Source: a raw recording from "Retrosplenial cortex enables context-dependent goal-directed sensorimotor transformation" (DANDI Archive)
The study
Thirsty head-fixed mice learn to lick for water within 1 s of a 3 ms single-whisker deflection, but only during one of two background noises, which alternate every 20 trials. Licking after a 10 ms tone is always rewarded. The authors ask how context changes the flow of cortical activity from sensation to movement.

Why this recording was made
It is one of many task sessions, not chosen for what it shows. Awake mouse RD039; left dorsal cortex, widefield through the cleared skull; GCaMP6f in layer 2/3 excitatory neurons (line inferred), brighter meaning more population calcium. One dF/F panel, -2.5% (black) to +6.5% (white), relative to each pixel's 25th percentile. Anterior right, lateral up, midline at the bottom; top right corner is outside the brain. Pink noise (whisker rewarded). Whisker deflection 2.9 s, first lick ~3.4 s; tone 16.2 s, lick ~16.7 s; tone 25.4 s, lick ~25.8 s; water each time. Other movements are not listed. Clip 0 to 29.85 s, 200 frames, 15 raw frames averaged into each (0.15 s). Pixels 27.8 µm, enlarged 2x. Single cells are unresolved; blood volume and movement also alter brightness; no haemodynamic, motion or bleaching correction.

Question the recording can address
Does the cortical signal change around the whisker deflection, tones and licks, and if so where and when?

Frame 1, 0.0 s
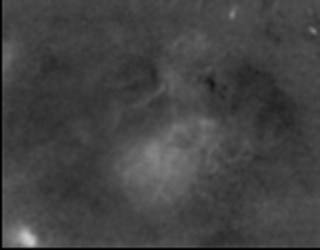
Layer 2/3 excitatory neurons across the left dorsal cortex are mostly near their quiet level, with one modestly active territory. These pyramidal cells receive input from deeper layers, thalamus and other cortical areas, and connect sensory with motor and frontal regions. When they spike, calcium enters and GCaMP6f brightens, so each pixel reports pooled activity from many cell bodies and their processes, over tenths of a second.

In mice, a whisker deflection is normally relayed through brainstem and thalamus to the opposite barrel cortex, then to secondary somatosensory and whisker motor cortex; licking engages tongue-jaw motor areas. The experiment asks how a trained, thirsty mouse routes a brief touch into a lick when the background noise says it will be rewarded, with tones as an always-rewarded comparison.

Now, 2.9 s before the deflection, a broad patch between midline and lateral cortex sits about 1% above baseline, probably limb and trunk somatosensory cortex, while frontal cortex is at or slightly below baseline. This could be spontaneous activity or small body movements, which aren't listed. Fine branching lines follow surface vessels, so blood volume or brain motion contributes. The small, intense spot at the posterior midline corner can't be assigned confidently to neurons.

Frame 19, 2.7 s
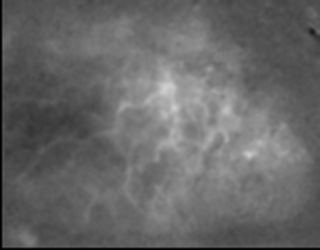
Before any whisker deflection, the cortex goes through its own cycle of activity, quiet and renewed activity. The probable limb and trunk somatosensory patch brightens and tightens at 0.3 to 0.5 s, then falls below baseline by 0.9 s. At 1.1 s it fires again for a moment, reaching about 1% in tissue between still-dark vessels, then sinks to about -2% until 1.8 s. Reduced firing is one likely cause of the dips. Branching vessels are among the darkest parts at 0.9 and 1.4 s, however, so dilating vessels probably add to them: active neurons recruit blood flow about a second later, and haemoglobin absorbs the light.

From 2.1 s the signal recovers in lateral and frontal cortex, and by 2.7 s a broad central-to-frontal territory sits roughly 2 to 3% above baseline. Such widespread rises in awake mice often accompany whisking, body movement or arousal, probable here but unrecorded. Vessels now stand out bright, suggesting less blood or a small brain shift, so part of the rise isn't calcium. The coming touch will therefore land on an already elevated cortex, making its response harder to isolate.

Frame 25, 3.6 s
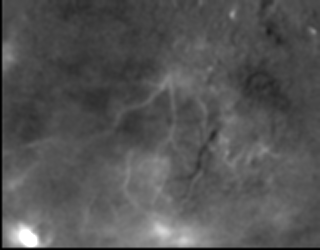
Whisker cortex responds within a fraction of a second of the touch, on top of a broader rise. By 3.0 s the expected primary whisker (barrel) site steps up by about 1.5%, to 3.4%, and secondary somatosensory cortex by about 1.2%, both somewhat more than the tissue around them. In other mice a single-whisker deflection evokes focal responses in just these two areas (PMC8285666), so touch probably drives this part. Probable limb and trunk cortex rises nearly as much and peaks slightly later, near 5% at 3.1 s, as whisker cortex begins to ease; far anterolateral cortex dims slightly. The posterior midline spot and paired bright and dark features anterolaterally appear abruptly at 3.0 s, which suggests the brain shifted as the mouse moved, before its first lick, so movement feedback could explain this central rise as well as spread of the touch signal.

By 3.3 s activity is fading laterally and persists medially. At 3.5 to 3.6 s, around licking, lateral cortex is near or below baseline while a patch beside the midline has brightened. In a calcium-insensitive GFP mouse performing this task, the midline also brightens abruptly before a lick, so displacement or blood could account for it. No distinct rise marks the tongue-jaw areas. Calcium clearance could explain much of the rapid lateral fall, with a darkening vessel suggesting some blood inflow or motion.

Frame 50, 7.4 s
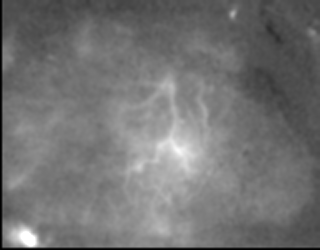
After the rewarded lick, the cortex falls quiet apart from one short burst, then reactivates with no listed stimulus. By 4.2 s frontal and central areas have dimmed while medial and posterior patches persist. Probable limb-trunk cortex then fires briefly, jumping from about 0.6% to 2.4% at 4.4 to 4.5 s and fading by 4.7 s; the posterior midline spot does not rise with it, so a brain shift is less likely. By 4.8 s nearly the whole sheet is close to or slightly below baseline. Lower firing and calcium clearance probably contribute. A darkened posterior vessel, 1 to 2 s after the peak, also fits blood inflow.

Activity returns in central and posterolateral cortex at 5.4 s, is broad by 6.2 s, and by 7.4 s concentrates in the probable limb-trunk territory at roughly 5%. This last step is abrupt, and the posterior midline spot and anterolateral bright spot reappear with it, as around the touch, so the mouse has probably moved again. Limb feedback could drive this focus, though the brightest part lies along a vessel branch, where lower blood volume or motion would exaggerate it. A comparable central rise without a whisker stimulus weakens the case that touch drove the limb-trunk part of the response at 3.1 s.

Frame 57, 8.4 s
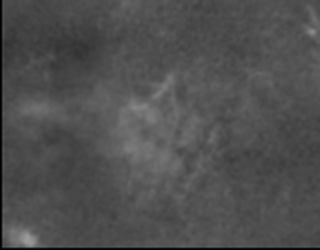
Neurons in the probable limb-trunk territory now fire a strong, concentrated burst, the largest response so far, with no listed stimulus. Its position, about 2 mm anteromedial to barrel cortex, suits forelimb somatosensory cortex. The rise takes about 0.3 s: the focus intensifies at 7.5 s and exceeds the 6.5% display ceiling at 7.7 to 7.8 s, while posterior cortex is already dimming, so this is not simply a cortex-wide rise. Activity now fills the tissue between vessels, which makes the vessel explanation raised at 7.4 s less sufficient and favours pooled calcium.

A limb or postural movement, with its sensory feedback, is a probable cause; shifting bright features at the anterior edge fit brain movement but don't identify the action.

The burst is sustained, still near 5% at 8.1 s and 4% at 8.2 s, then collapses to about 0.6% by 8.4 s, with most other cortex near baseline and a trace left on its posterior side. Neurons have probably stopped firing together, with calcium clearance following. The drop comes within one 0.15 s frame and is accompanied by smaller falls elsewhere, so early blood inflow or the brain settling back may sharpen it. This unprompted burst exceeds the response around touch, underlining how strongly ongoing activity can mask sensory signals.

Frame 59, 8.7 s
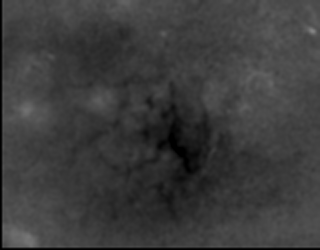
The territory that burst at 7.7 to 7.8 s is probably now receiving its blood supply response. A branching vessel pattern darkens inside that territory, starting along one trunk on its anterior side at 8.6 s and spreading into finer branches by 8.7 s, when the trunk reaches the display floor, at or below -2.5%. A lag of just under a second fits functional hyperaemia: active neurons and astrocytes signal arteriole muscle to relax, and the added haemoglobin absorbs light.

Brain movement probably contributes, since the posterior midline spot fades by 8.7 s, but it was still bright at 8.6 s when the vessel had begun to darken, so movement alone is less likely.

Tissue between the branches also slips below baseline, through calcium clearance, lower firing or capillary filling, which this recording can't separate. Two small posterolateral patches stay about 1% up, so the drop is not uniform. This dip shouldn't be read as neuronal silencing.

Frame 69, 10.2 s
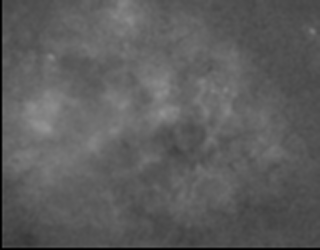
The blood supply response to the burst probably peaks and then recedes. From 8.9 to 9.2 s the darkening spreads from the vessels until most of the former focus is at or below the -2.5% floor, about 1.1 to 1.5 s after peak activity. Dilating arterioles feeding blood into the capillary bed would produce this order and match to the active territory; reduced firing and calcium clearance may add to it. The floor hides the true depth. The posterior midline spot flickers up at 8.9 s but fades by 9.2 s while the dip persists, so movement is a minor contributor at most.

Tissue recovers between 9.5 and 9.9 s, leaving the anterior trunk dark longest. That is quick for vessel relaxation alone, so renewed firing probably offsets lingering absorption. Posterior cortex rises first, above baseline from 9.3 s, and by 10.2 s posterolateral and central cortex are about 1 to 2% up in patches, with most of the former focus and frontal cortex near baseline. With no listed stimulus, spontaneous activity or whisking could explain this.

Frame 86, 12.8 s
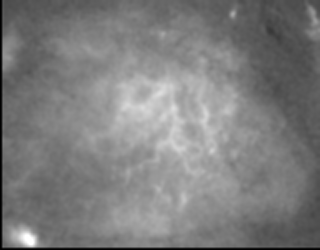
Cortical neurons run through another unprompted cycle: patchy activity, a dip, then a broad rise. By 10.7 s two separate groups strengthen to roughly 2 to 3%, one central and one posterior, probably in or near visual cortex. By 11.1 s the central activity has shifted toward the midline, and the posterior midline spot has reappeared, so the mouse probably moved. The posterior patch outlasts the central one, lingering at 11.4 s.

By 11.8 s posterolateral and central cortex sit at or below baseline while cortex beside the midline stays slightly up. Coming about a second after the central patch, this dip fits blood inflow, with reduced firing probably adding to it.

Activity recovers slowly from 12.2 s, then jumps across most of the sheet between 12.6 and 12.8 s, to roughly 3 to 4% centrally, sparing the anterolateral edge. The barrel site alone gains about 1.7%, as much as around the touch, with no whisker stimulus. Movement or arousal is a likely driver, because the posterior midline spot brightens in the same instant. Vessel branches are brightest, so lower blood volume or brain shift exaggerates the rise, but the tissue between them rises too, which favours a calcium component. The next tone is still 3.4 s away.

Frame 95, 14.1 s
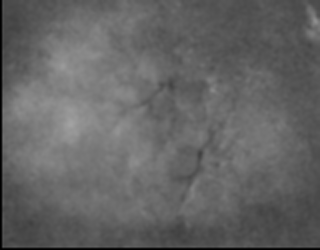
Neurons in the probable limb-trunk territory fire a second strong, unprompted burst, in two pulses. The first spreads widely, from lateral face somatosensory cortex to medial limb-trunk cortex, and saturates most of the central zone by 13.0 s before easing at 13.2 to 13.4 s. The second returns to the same limb-trunk site, saturating it at 13.5 s and extending posteriorly at 13.7 s, while lateral cortex stays below the ceiling, so it is more compact but does not move to a new body-map zone. Repeated limb or postural movement could recruit the same neurons twice, but the mouse's action is unrecorded.

The posterior midline spot, bright until 13.2 s, is gone by 13.4 s while the second pulse builds. The burst therefore doesn't simply track that brain shift, which favours calcium. The barrel site also sits above 4%, more than after the touch.

The focus fades from 13.8 s and is near 1% by 14.1 s, over about 0.4 s, slightly slower than the 0.3 s it took to build. Lower firing and calcium clearance probably dominate, while the anterior trunk and another branch darken, suggesting blood inflow as after the 7.7 s burst. Posterolateral cortex stays about 2% up, so activity there outlasts the focus. The tone is still 2.1 s away.

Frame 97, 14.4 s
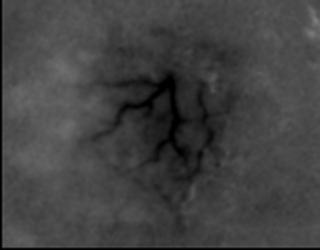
The vessels serving the probable limb-trunk territory are probably dilating again, repeating the blood supply response that followed the first burst. Faint segments at 14.1 s become a connected tree by 14.3 s, and its main trunk and branches reach the display floor by 14.4 s, about 0.7 to 0.9 s after the medial burst peaked. The tree is thickest at its lateral end and tapers posteriorly and toward the midline, as expected of middle cerebral artery branches, though flow itself isn't visible.

The same sequence after two separate bursts strengthens the link between neuronal activity and blood inflow. Brain movement looks less important this time: the posterior midline spot stays absent, the anterolateral features hold their place, and most branches lack bright edges.

Tissue between branches dims less, to slightly below baseline, while posterolateral cortex fades toward baseline and frontal cortex settles near it. Calcium clearance and capillary filling could both contribute, so this dip again can't be read as silencing.

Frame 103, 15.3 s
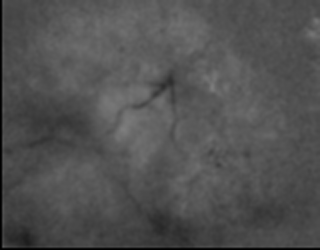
The blood supply response to the second burst probably peaks, then gives way to renewed neuronal activity. Darkening thickens along the vessels and spreads through the tissue toward the midline by 14.7 s, about 1.2 s after the medial burst peaked, close to the 1.3 to 1.5 s lag after the first. Arteriole dilation followed by capillary filling would give this order, with calcium clearance adding to it.

Recovery is fast: the anterior branches and finer twigs fade first, from 14.8 s, while the main trunk and its posterior branch stay darkest. By 15.3 s the tissue between them is about 1% above baseline, as is lateral cortex. Vessel relaxation alone would probably be slower, so returning firing likely contributes.

Meanwhile a posterior vessel and surrounding cortex darken from 14.8 s, soon after the posterior patches faded, perhaps as blood inflow reaches that region later. With the tone 0.9 s away, its baseline is still shifting.

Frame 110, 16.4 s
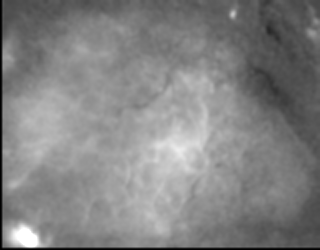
Neurons reactivate in scattered groups before the tone, then auditory and central-medial cortex respond abruptly around it. From 15.5 to 15.9 s, as the vessel tree fades, a patch at the expected tongue-jaw somatosensory site, anterior to the main trunk, builds to roughly 3%, and a posterior, probably visual, patch follows. A compact focus beside the trunk appears at 16.1 s. All three precede the tone, so spontaneous activity or small movements must explain them.

At 16.2 s the expected auditory site brightens by about 1%, to 2.2%, more than its surroundings, and nears 3% by 16.4 s. Tone-driven auditory neurons are the likely source, though a similar focus appeared at 7.4 s with no listed sound.

The medial part of the probable limb-trunk territory, about 2% at 16.2 s, becomes the brightest neural zone by 16.4 s, at roughly 5%, while frontal and posterior cortex also rise. This precedes the listed lick at about 16.7 s, so tone-triggered arousal, posture change or lick preparation are candidates. However, the posterior midline spot and anterior-edge features return at 16.2 s, suggesting movement. The anterolateral vessels darken too abruptly for typical blood inflow, which also favours brain shift, and bright vessel outlines mean that motion exaggerates some of this rise.

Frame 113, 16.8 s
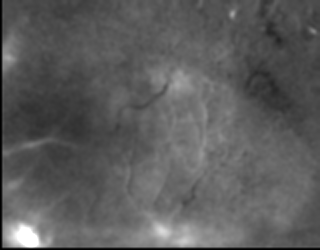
Central neurons peak before the listed lick, then activity falls across most of the cortex as licking begins. At 16.5 s the probable limb-trunk focus becomes a continuous band at roughly 5%, reaching posteriorly and medially, while the posterior patch is already shrinking. By 16.8 s the band is down to about 2%, tongue-jaw somatosensory cortex has halved to 1.6% and posterior cortex has slipped just below baseline, consistent with less firing and calcium clearance, perhaps with early blood inflow.

Patches beside the midline do the opposite and strengthen from 16.6 s, exactly as around the first lick, so the change is tied to licking or its accompanying posture. Medial motor neurons could contribute, but the posterior midline spot is saturated throughout, and in a calcium-insensitive GFP mouse doing this task the same band brightens around licking. Brain displacement or blood is therefore the safer reading.

A small lateral patch at the end of the main vessel trunk also outlasts the fall, but it has a darker partner just behind it, and the same pair appeared around the touch, so it too is probably displacement. A posterior vessel that turns bright abruptly at 16.5 s supports this. No clear rise marks the tongue-jaw motor area.

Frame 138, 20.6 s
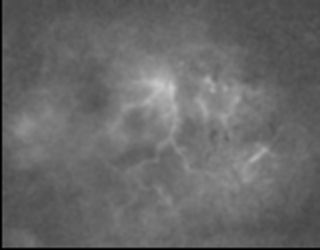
After the rewarded lick, probable limb-trunk cortex fires one more brief burst, then central cortex repeats its sequence of blood inflow and broad reactivation, with no listed stimulus. The focus jumps from about 1.5% at 17.4 s to 3.5% at 17.6 s and is back near 1% by 17.9 s. The posterior midline spot is nearly absent, so calcium is more likely than a brain shift. From 17.9 to 18.3 s the main vessel trunk and the medial tissue darken. This follows the small burst by only 0.3 to 0.7 s and the 16.5 s peak by 1.4 to 1.8 s, so both may feed the blood response.

Frontal cortex stays modestly active through this dip, and by 18.8 s two patches join behind it, one posterolateral near auditory cortex and one in posterior cortex. Activity spreads across posterior, central and frontal cortex by 19.4 s, and at 20.0 s the expected tongue-jaw somatosensory site reaches about 4%. The posterior midline spot stays faint, so a large brain shift is less likely; small mouth movements, whisking or arousal could drive the rise.

By 20.6 s the tissue is fading while the vessel tree stays bright. The vessels have probably narrowed after their dilation, so less haemoglobin absorbs light, and part of this remaining brightness isn't calcium.

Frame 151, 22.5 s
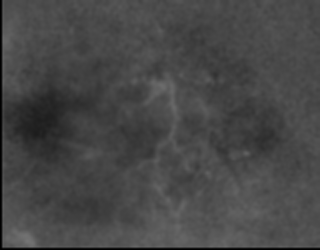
Small neuronal groups take turns being active before the whole sheet quietens, with no listed stimulus. A posterior, probably visual, patch is strong at 20.9 s with one beside the midline; a lateral patch anterior to the main trunk, at the expected tongue-jaw somatosensory site, reaches about 3% at 21.1 to 21.3 s, and medial limb-trunk cortex roughly 3 to 4% at 21.9 s. Small movements or ongoing exchange between areas could recruit these zones. Glow around the trunk's lateral end fades and returns by 21.6 s, which suggests that neurons near the vessels add to their brightness.

By 22.2 s most activity has collapsed, and by 22.5 s much of the cortex is slightly below baseline. The former posterior patch is darkest, at about -1 to -1.5%, some 1.5 s after its activity, which fits capillary filling or reduced firing. The central vessels remain brighter than nearby tissue, unlike the earlier dips, so lower firing and calcium clearance probably matter more there. The posterior midline spot flickers at 21.8 s and is only faint by 22.2 s, so movement may contribute a little.

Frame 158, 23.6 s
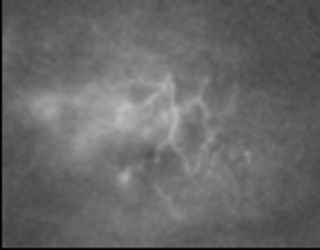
Neurons in and around whisker cortex reactivate after the quiet spell, again with no listed stimulus. The dip deepens slightly at 22.6 s, and posterolateral cortex recovers first, by 22.8 s. At 23.0 s the expected barrel site jumps by about 1.7% in one step, secondary somatosensory cortex rises with it, and a separate posterior, probably visual, patch appears. This is the whisker-area pairing seen at the touch, arising unprompted; spontaneous whisking or the mouse brushing its own whiskers could cause it, but neither was recorded. By 23.6 s the barrel site reaches roughly 3.4%, as high as after the touch, and merges with the posterior patch through tissue that may include parietal cortex, while the most posterolateral activity eases and frontal cortex is about 1% up.

The posterior zone swings from about -1.4% to +1% in roughly half a second, more at the patch's centre, probably too fast for vessel relaxation alone, which favours renewed firing. The posterior midline spot stays absent, so a large brain shift is less likely. Bright vessel branches still suggest lower blood volume or a small shift, as may the compact medial focus at a branch end. The tone is 1.8 s away.

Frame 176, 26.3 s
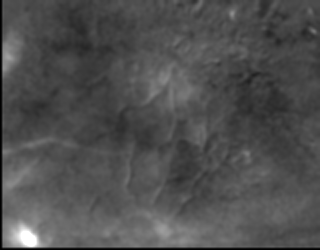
Neurons pass activity from posterior to lateral and frontal cortex, then auditory and central-medial cortex rise abruptly around the tone and the sheet reorganises as the mouse licks. The posterior patch fades by 24.4 s, while a lateral patch at the end of the main vessel trunk, probably face somatosensory cortex, strengthens. It eases, then climbs from 25.2 s to about 4% at 25.4 s, starting before the tone.

At 25.5 s, just after the tone, the expected auditory site reaches about 3%, standing out from its surroundings as at the first tone, though its rise had begun slightly earlier. Limb-trunk cortex jumps from about 2.6 to 4.5% and retrosplenial cortex from 1.5 to 3.8%, before the lick. Tone-evoked arousal or movement could drive this, but the posterior midline spot saturates in the same instant.

By 25.8 s, around the lick, central activity is falling and cortex beside the midline has brightened, as around both earlier licks. The link to licking is consistent, but the saturated spot and sudden bright posterior vessels mean brain displacement recurs with it too. Tongue-jaw areas fall rather than rise.

By 26.3 s much of central and posterior cortex is at or slightly below baseline. Lower firing and blood inflow could contribute, but paired bright and dark vessel edges prevent a clean reading.

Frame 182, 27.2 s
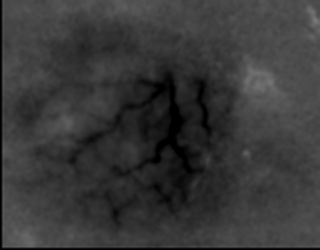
Neurons in the probable limb-trunk territory fire a brief burst while their blood supply is already changing. From 26.6 s, patches on both sides of the main vessel trunk brighten, peaking at about 2.5% at 26.9 s, then fade sharply by 27.0 s with no listed stimulus. The posterior midline spot is nearly gone, so a large brain shift is unlikely, though small limb movements could drive the burst.

The vessel tree starts darkening at 26.6 s, before the burst peaks, and its trunk reaches the display floor by 27.2 s. Inflow triggered by this burst alone would be too early, so the vessels are probably also responding to activity around the tone and lick, about a second earlier, or to arousal. In a calcium-insensitive GFP mouse doing this task, vessels and sensorimotor tissue also darken after licking. Added blood probably hastens the apparent end of the burst, alongside calcium clearance.

Tongue-jaw motor cortex shows no rise and slips to about -0.6% by 27.2 s. A small ring-like patch farther anterolaterally brightens by 1 to 2%, but it lies some 1.5 mm from the expected tongue-jaw motor site and darkened during the licks, so vessels or displacement are likelier than neurons.

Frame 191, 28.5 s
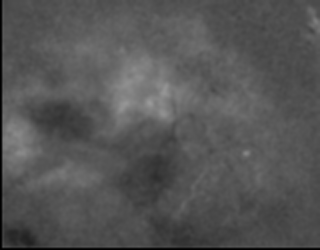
The blood supply response probably peaks, then neurons reactivate along its lateral edge. Darkening spreads from the vessel tree into the tissue between its branches, and from 27.3 to 27.8 s much of the medial limb-trunk territory is at the display floor, with a dip of about 2% reaching posterior cortex. Arteriole dilation followed by capillary filling fits this order. The floor is reached only about 0.5 s after the modest 26.9 s burst, sooner than after the larger ones, which supports an added contribution from earlier tone-and-lick activity or arousal.

Recovery runs lateral to medial. Lateral somatosensory cortex behind the trunk's end brightens from 27.9 s and reaches about 2.5% by 28.5 s, brightest at the expected barrel site, while medial tissue stays dark longest. This regional rise above baseline favours renewed firing, perhaps with whisking, over vessel relaxation alone. A far posterior patch also rises to about 2% beside a still-dark zone. The posterior midline spot falls below baseline by 28.5 s, so a small brain shift remains possible.

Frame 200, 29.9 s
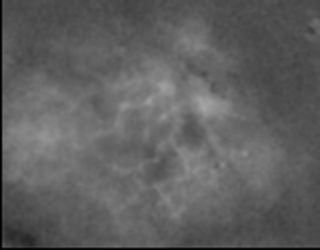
Neurons reactivate from separate patches into a broader pattern as the blood supply response recedes. The far posterior, probably visual, patch peaks at 28.8 s and is lost by 29.4 s, while activity behind the vessel trunk's lateral end also fades. Activity then returns across a wider posterior zone, reaching about 2% by 29.9 s. A lateral patch, possibly mouth or forelimb sensorimotor cortex, flickers on at 29.4 s and returns at roughly 3%. Spontaneous activity or small movements could explain both.

From 29.1 s the vessel tree turns bright while medial limb-trunk tissue recovers to near baseline, leaving one dark island there and another newly dimmed beside the trunk. Vessels narrowing after dilation would fit, with capillaries still filled or firing low in the islands, though a small brain shift could also brighten the outlines.

The clip ends with cortex changing unprompted; signals near touch, tones and licks exist, but single trials can't separate them from movement, blood and ongoing activity.

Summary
Layer 2/3 excitatory neurons pool sensory, motor and internal input, and GCaMP6f reports their spiking as calcium; the blood supply that follows their activity alters the same light. Throughout the clip the cortex cycled between quiet and active states, mostly without a listed stimulus. Probable limb-trunk somatosensory cortex dominated. It brightened around the touch (3.0 to 3.1 s), burst more strongly unprompted at 7.7 to 7.8 s and 12.9 to 13.7 s, rose abruptly after both tones (16.4 to 16.5 and 25.5 s) and fired smaller bursts at 17.6 and 26.9 s. Whisker, auditory, tongue-jaw and posterior areas joined in shifting combinations, notably tongue-jaw somatosensory cortex at 20.0 s and barrel cortex at 23.0 to 23.6 s.

Vessel trees darkened after several of these peaks (8.7, 14.4, 18.0 and 27.2 s), then the dimming spread into tissue, as expected of arteriole dilation and capillary filling. Renewed activity probably hastened recovery. By 29.9 s posterior and lateral cortex were active again while vessels stood out bright.

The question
Yes for timing, only partly for cause. By 3.0 s, within 0.15 s or so of the touch, the expected barrel site steps up by about 1.5% and secondary somatosensory cortex by 1.2%, on a broad rise that peaks in limb-trunk cortex near 5% at 3.1 s. Around each tone the expected auditory site stands out by roughly 0.6 to 0.8% more than before (16.2 to 16.4, 25.4 to 25.5 s), though its second rise began slightly early. Limb-trunk cortex then reaches 4.5 to 5% before the lick. Around all three licks (3.5, 16.6, 25.8 s) the midline brightens while tongue-jaw areas fall. The broad parts can't be assigned to touch, tone or licking: similar jumps occur unprompted at 7.4 and 12.8 s, and brain movement accompanies every one. With one noise context, context effects can't be tested.

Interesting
1. Vessels darken about 0.7 to 0.9 s after two strong bursts peak (8.7, 14.4 s), with tissue following by 1.1 to 1.5 s. This probably shows functional hyperaemia; I am fairly confident, and a calcium-insensitive GFP mouse in this task also shows vessels and sensorimotor tissue darkening, 1 to 2 s after licks. At 27.2 s darkening began before the burst peaked, so arousal or earlier activity may also drive it. Reflectance imaging at haemoglobin-absorbing wavelengths and pupil tracking would test this.

2. The change at 3.0 s resembles the touch responses of two other GCaMP mice in this dataset more than all but one of the clip's 199 frame-to-frame changes, and the GFP mouse shows no such match. In other work a whisker deflection likewise excites primary and secondary whisker cortex (PMC8285666). The best match, however, is the unprompted event at 23.0 s, perhaps whisking. Confidence is moderate. Whisker videography and averages over many trials would separate evoked from spontaneous events.

3. The midline's three largest local brightenings coincide with the three listed licks. Displacement or blood is likelier than neurons: the posterior midline spot saturates on all three, and the GFP mouse's midline brightens similarly by up to about 4%. Confidence is moderate. Motion-corrected averages with a calcium-independent reference channel would test it.

